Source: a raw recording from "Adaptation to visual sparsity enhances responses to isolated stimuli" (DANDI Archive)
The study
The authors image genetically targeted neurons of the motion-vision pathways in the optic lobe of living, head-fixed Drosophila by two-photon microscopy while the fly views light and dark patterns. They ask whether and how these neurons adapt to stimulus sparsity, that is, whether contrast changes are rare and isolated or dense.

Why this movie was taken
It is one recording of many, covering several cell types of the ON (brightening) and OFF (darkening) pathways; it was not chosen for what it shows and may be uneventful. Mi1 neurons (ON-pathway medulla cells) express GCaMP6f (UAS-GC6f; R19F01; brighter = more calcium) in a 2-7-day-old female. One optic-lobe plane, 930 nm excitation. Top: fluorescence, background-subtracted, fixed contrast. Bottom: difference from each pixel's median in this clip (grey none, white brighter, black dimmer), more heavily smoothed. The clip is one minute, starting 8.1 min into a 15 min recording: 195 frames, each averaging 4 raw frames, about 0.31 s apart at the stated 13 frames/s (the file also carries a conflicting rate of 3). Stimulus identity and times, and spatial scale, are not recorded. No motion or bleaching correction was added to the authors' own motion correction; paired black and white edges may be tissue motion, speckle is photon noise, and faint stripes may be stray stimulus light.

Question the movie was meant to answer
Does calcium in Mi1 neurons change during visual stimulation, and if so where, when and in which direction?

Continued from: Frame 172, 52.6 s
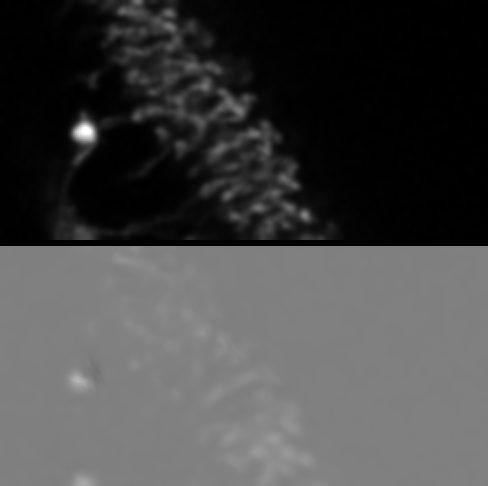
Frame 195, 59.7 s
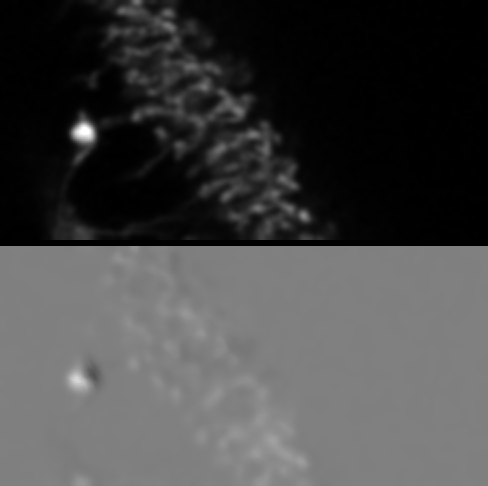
The Mi1 arbors stay mildly above their median and show one small, stepwise gain near the end. From 52.6 to 55.1 s GCaMP6f brightens slightly across many columns, by 2–3%, still most in the half nearer the separate patch, while the cell body barely moves. Such a gradual rise could reflect a small sustained depolarisation, but slow focus drift fits as well.

By 56.0 s the cell body has slid away from the band, and a dark fringe along the band's far edge shows the arbors shifting with it. Then, with the tissue still, the band gains about 7% between 56.3 and 56.9 s, and 11% at the end nearer the patch. The gain holds until about 58.2 s and eases back by 59.7 s. The cell body does not brighten and the separate patch rises only slightly, so displacement and a field-wide change explain this poorly. A weak Mi1 calcium rise in those columns is likely, lasting about 2 to 3 s.

Over the minute, calcium probably fell clearly twice across many columns, from 0.0 to 2.8 s and from 32.6 to 34.8 s, with recovery each time; other changes were small. Without stimulus times, neither visual responses nor adaptation can be established.

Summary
Mi1 neurons repeat column by column across the medulla. From other work, brightening relieves L1's glutamatergic inhibition, so Mi1 depolarises and excites T4; darkening does the reverse. GCaMP6f reports the resulting calcium slowly. Here calcium in the labelled arbors probably fell substantially twice. From 0.0 to 2.8 s the band lost nearly half its signal, then rose about 60% by 3.4 s. From 32.6 to 34.8 s it lost about a third, most in the half nearer the separate arbor patch, and recovered by 37.2 s. A 14% fall at 6.2–6.8 s is probably real too. Between these, movement and focus dominated the picture: the imaged plane shifted strongly from 3 to 5 s and again from 12.6 to 17 s, as the dim cell body became bright. Smaller dips came at 19.4 and 30.5 s in the patch-side half and briefly across the band at 41.2 and 46.5 s. Small gains in that half appeared at 32.3, 49.2 and 56.9 s, and the arbors ended slightly above their median there.

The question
The movie answers this largely for calcium change and not at all for visual drive. In both main falls many columns dimmed together with a decelerating course, time constant about 1 s. In the first, the cell body and separate patch stayed nearly level and the arbors kept dimming after the tissue stopped sliding at 1.2 s. In the second, the arbors had dimmed 13% at an unchanged position by 33.2 s, while the patch stayed level and the cell body later lost only about 8%. A slow focal drift from 9 to 12.6 s changed the patch and cell body yet moved the band's total by less than 10%, so focus alone is a weak explanation, though local tilt cannot be excluded. The rise from 3.4 to 5 s does overlap a depth change. Two other Mi1 recordings of this dataset swing roughly tenfold or more, so this plane's arbors respond weakly for most of the minute, or their drive hardly changes. Without stimulus times, no change can be assigned to brightening or darkening, and adaptation cannot be assessed.

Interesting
First, the two large falls share the same time course, with their lows 32 s apart, as a repeated dark period might produce. Two events cannot establish a repeat, and my confidence is low to moderate. Both coincide with a slide of the tissue toward the band's far edge. Recording stimulus times beside a calcium-insensitive red marker would separate vision from movement.

Second, the half of the band nearer the separate patch changes most, both down (32.6–34.8 s) and up (32.3, 49.2, 56.9 s). Those columns could view the stimulated part of the visual field, or that region could be more sensitive to tilt. I have moderate confidence that it is calcium. Mapping receptive fields would test it.

Third, the cell body appears linked both to the separate patch and, by a second thin neurite visible at 13.2 and 59.7 s, to the band. This could be one branching cell, possibly not Mi1, or overlapping processes from several cells. My confidence in a true connection is low. Sparse multicolour labelling with a high-resolution stack would resolve it.

